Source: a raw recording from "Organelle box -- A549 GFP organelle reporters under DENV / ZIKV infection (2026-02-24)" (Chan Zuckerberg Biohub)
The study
Live human lung adenocarcinoma A549 cells, each well carrying one GFP-tagged organelle marker, were imaged in 3D every 6 h as uninfected controls (two wells) or after adding Dengue or Zika virus. The archive gives no virus dose and says only that filming began a few hours after virus was added to the infected wells.

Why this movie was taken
It is one of 17 uninfected control fields for this marker, from well A2, for comparison with Dengue (well C2) and Zika (well D2) fields. Nobody chose it for what it shows. Left, grey: GFP-tagged TOMM70, marking the mitochondrial outer membrane, as a maximum projection that may not span the whole cell depth; gamma 0.7, fixed contrast, brightest parts can saturate. Right: label-free phase of the same field, one plane. There is no nuclear or infection marker. 0.352 µm per pixel; spinning-disk confocal. Only 4 frames, at 0, 6, 12 and 18 h after the first, so cells can move, divide or detach unseen between frames. No correction for bleaching, drift or focus. Fields of one well may overlap and are not independent replicates.

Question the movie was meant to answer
In uninfected cells, what do the mitochondrial marker and the cells look like over 18 h, and does anything change, as a baseline for infected wells?

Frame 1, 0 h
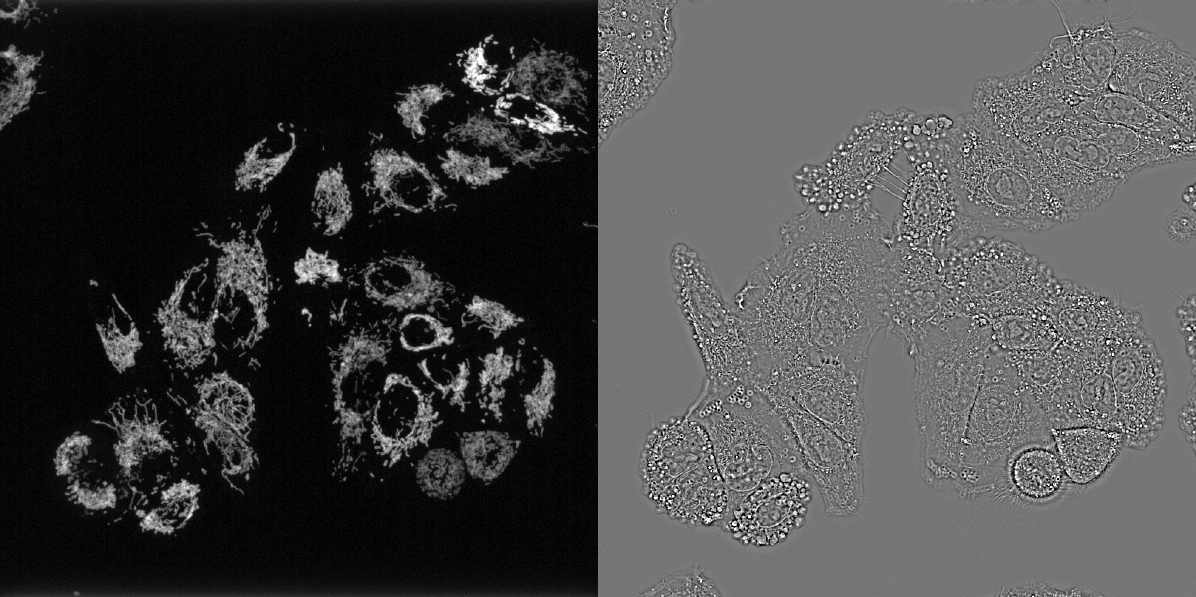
A549 cells are epithelial-like lung carcinoma cells that grow as spreading islands, and their mitochondria form a network that constantly fuses, divides and travels along microtubules. TOMM70 sits in the outer membrane, where it receives chaperone-bound precursor proteins for import; in other work it also helps relay antiviral signals through MAVS [PMC7583919]. The tag therefore reports mitochondrial shape and position, not respiration or membrane potential. Dengue and Zika have been reported to elongate or fragment mitochondria depending on the cell, so this uninfected field shows how much variation exists without virus.

The cells are mostly attached and flat, joined into islands with free space around them. Most keep threadlike mitochondria packed around a dark nucleus, with tubules thinning toward the edge. Variation is already large: one cell confines its mitochondria to a tight perinuclear ring, another to a compact clump, and two neighbours carry much brighter, thicker mitochondria, probably from higher tagged-protein levels, although saturation may add to their apparent thickness. Several cells are covered in round, refractile blebs or vesicles, yet tubules persist where they can be resolved. One rounded cell with retraction fibres and dim, dispersed mitochondria is probably in mitosis, though early detachment is possible; without a nuclear marker I cannot tell. It touches a compact, sharply edged cell whose mitochondria are also dim and spread throughout, so the two could instead be sisters that have just divided.

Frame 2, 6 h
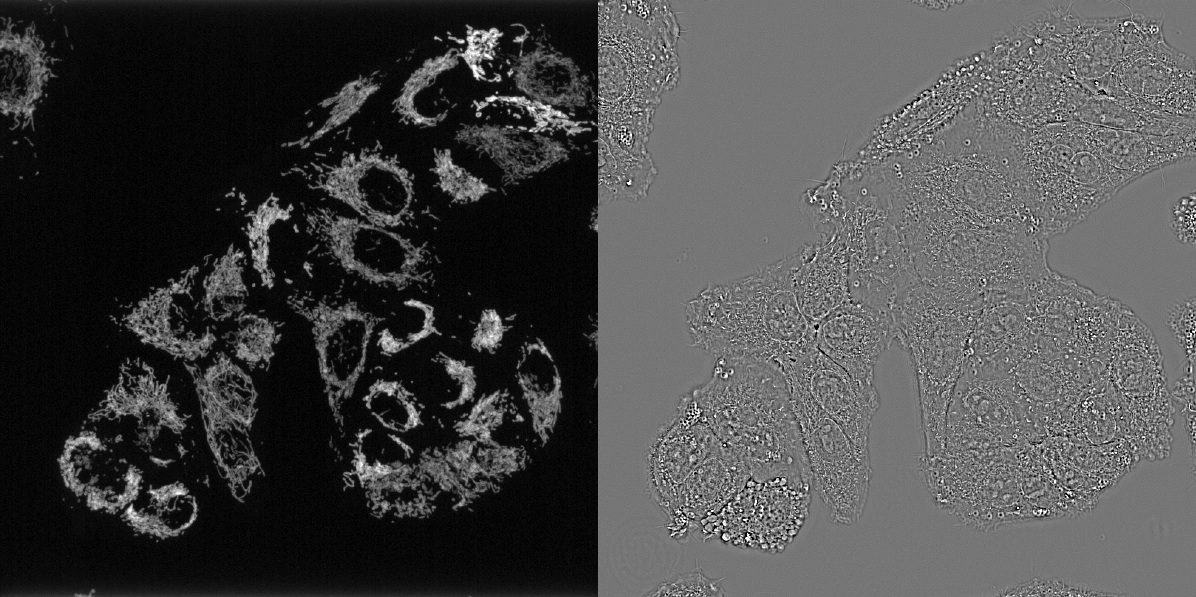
The island is spreading and rearranging while its mitochondria stay tubular; cells now cover about 56% of the field, up from 50%. Most of the cells that carried refractile blebs now look flat and smoother, and the gap bridged by thin fibres in the upper island has closed, so that surface state was mostly reversible. Its cause is unclear: in another control field beaded cells first appear at this time, so recovery from handling alone explains it poorly. One cell at the lower left is still densely covered, yet keeps mitochondria around its nucleus.

The rounded cell is gone, and flat cells with spread mitochondrial networks occupy that edge. At least three nuclei now lie where the rounded cell and its compact neighbour stood, all among mitochondria with the same low TOMM70 level. This fits division followed by re-spreading better than death, but the division went unseen, and detachment with neighbours moving in is not excluded.

Mitochondrial layout follows cell shape: an elongated cell at the free edge, still beaded along its margin, holds long tubules aligned with its axis, probably along microtubules, while more compact neighbours keep rings or crescents. The tight ring seen earlier may have opened into a crescent, if it is the same cell. Without virus, then, mitochondrial position and clustering vary considerably within 6 h, with no field-wide fragmentation.

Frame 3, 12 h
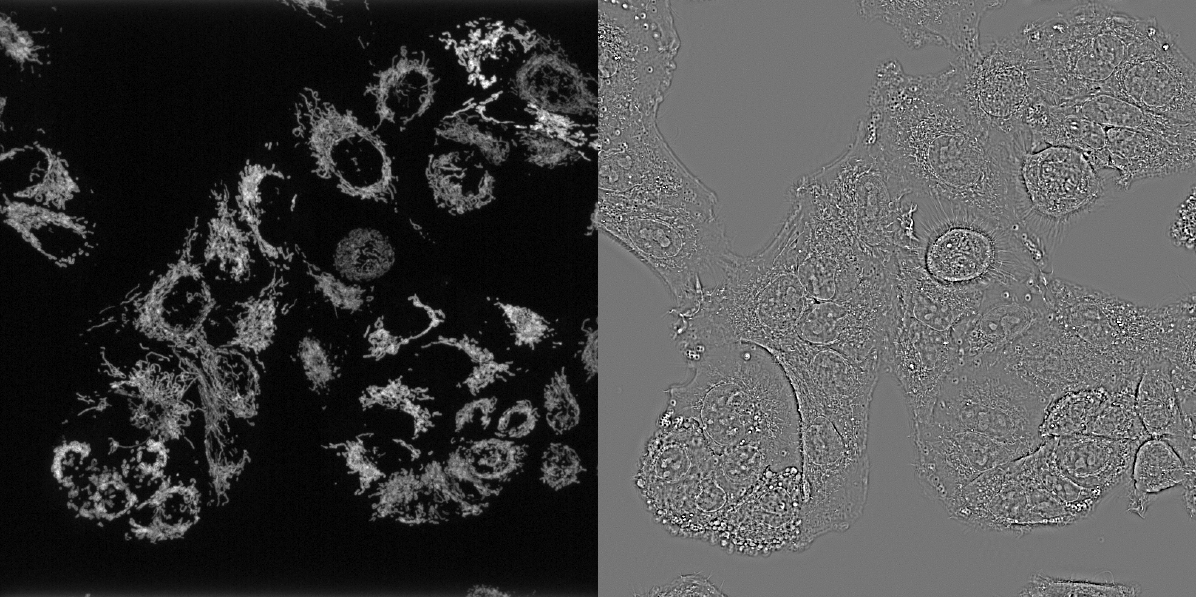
The uninfected cells keep proliferating and spreading, and mitosis now appears as a likely source of transient mitochondrial remodelling. Where the lower of two neighbouring ring-patterned cells lay, a cell has rounded up, still tethered by radiating retraction fibres. Its mitochondria have left the perinuclear ring and fill the cell as dim, short threads. In mitosis, CDK1 activates DRP1-driven fission [PMC8595210], and dispersal helps both daughters inherit mitochondria. This strengthens the earlier mitotic reading, though no chromosomes are marked; dimness may reflect a projection missing part of the taller cell, not TOMM70 loss.

A second cell with fibres, to its upper right, keeps brighter, curved tubules around a coarse-textured nucleus that can still be made out, so it is probably entering mitosis. At the lower right, four compact cells in two adjoining pairs, one with little mitochondrial rings, lie where two flat cells lay at 6 h; they are probably two sets of daughters, though no division was seen and cells could have come from outside the field. Small ring-bearing cells clustered at lower left could also be daughters.

Cells from the left have reached the island, while the lower-left cluster stays refractile and granular, so that surface state persists locally. Flat cells remain tubular.

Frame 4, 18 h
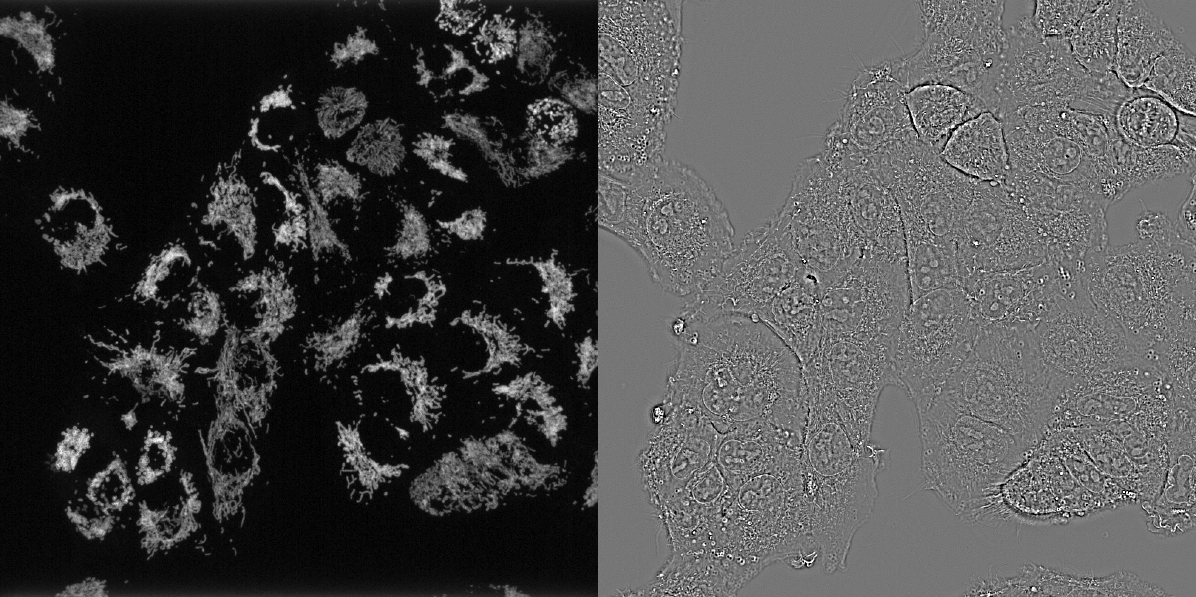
The uninfected cells pass through division and re-spread while keeping a tubular network. The cell that was rounded at 12 h is gone, and flat cells with dense mitochondria fill its place, as expected if it completed mitosis. Near the former ring-patterned cells, two adjoining compact cells hold dim short threads throughout; they are probably new daughters, though division was unseen.

The two TOMM70-bright cells at the upper right also appear to be cycling. Where the lower one lay, a rounded cell holds bright, dot-like mitochondria around a bar of coarse material across its middle in phase, as expected of a metaphase plate with mitochondria broken up by mitotic fission. Where the upper one lay, two equally bright compact cells now adjoin each other, probably its daughters. High TOMM70-GFP therefore does not seem to stop these cells entering mitosis. Fragmentation and dim, dispersed TOMM70 signal thus occur without virus and should be judged alongside cell shape. A refractile cell at the lower-right free edge, with retraction fibres and mitochondria throughout, may be contracting or entering division.

The lower-left cluster has largely lost its granular surface and flattened, so that state was slow to resolve, not permanent. Cells now cover about 73% of the field, against 65% at 12 h. Roughly half carry compact, one-sided mitochondrial crescents, compared with about a third at 12 h, perhaps reflecting centrosome position, while elongated neighbours keep long tubules.

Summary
A549 cells grow as adherent islands, and their mitochondria follow cell shape, probably along microtubules. TOMM70-GFP shows the outer membrane, so it reports mitochondrial form and position rather than function. At 0 h most cells held tubules around a dark nucleus, but rings, compact clumps and unusually bright, thick mitochondria were also present. Several cells had refractile, blebbed surfaces. By 6 h most of these had smoothed and the island had spread, and the lower-left cluster followed by 18 h. Cell cover rose from about 50% to 73% of the field.

Rounded cells with dispersed mitochondria appeared at 0 and 12 h and were replaced by flat cells within 6 h. At 12 h two pairs of compact cells stood where two flat cells had been. At 18 h a TOMM70-bright rounded cell held dot-like mitochondria around a plate-like bar, two bright compact cells had replaced the other bright cell, and two dim compact cells with short threads resembled new daughters. Repeated mitosis followed by re-spreading explains this best, although no division was seen and detachment or arrival from outside remains possible for individual cells. By 18 h the islands were more crowded and roughly half the cells carried one-sided mitochondrial crescents, while elongated cells kept long tubules.

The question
The movie answers this partly. Without virus, most flat cells keep a tubular network in all four frames, with no field-wide fragmentation or collapse of the TOMM70 signal. The field is not static, however: cells spread, crowd and very probably divide, refractile surfaces resolve (0 to 18 h), and crescents become more common (about a quarter of cells at 0 h, half at 18 h, by rough count). In another control field beaded surfaces first appeared at 6 h, so they come and go without virus and their loss is not a fixed time course. Dim, dispersed or dotted mitochondria appear in rounded cells (0, 12 and 18 h), so these patterns alone cannot indicate infection and should be compared within cell-shape classes. One field with 6 h gaps, uncorrected bleaching and focus, and possibly incomplete depth cannot establish rates or exact brightness, nor show what infection does.

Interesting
1. Two strongly TOMM70-bright cells at the upper right keep thick, clumped mitochondria from 0 to 12 h. By 18 h one appears to be in metaphase and the other seems to have become two bright daughters. High tagged-protein expression might alter outer-membrane organisation without blocking entry into mitosis, which argues against severe stress. Confidence is moderate for the divisions and low for the cause of the thickness, as saturation exaggerates it, mainly at 0 h. Sorting cells by GFP level and staining an independent mitochondrial marker would test it.

2. Rounded cells differ: dim and dispersed at 0 and 12 h, bright dots at 18 h. Brightness probably follows expression, since the 18 h cell lies where a bright cell was and nearly matches it. The difference between threads and dots could reflect mitotic stage or expression. Mitosis is likely at both 12 and 18 h, best supported at 18 h by the plate-like bar, and less certain at 0 h. A DNA marker, a caspase reporter and five-minute imaging would separate these.

3. One-sided crescents become commoner as crowding increases. Cell contacts could reposition the centrosome and draw mitochondria with it, but lineage or time after plating could also contribute. Confidence is moderate for the pattern, low for the cause. Plating at several densities with centrosome labelling, then briefly depolymerising microtubules, would test this.

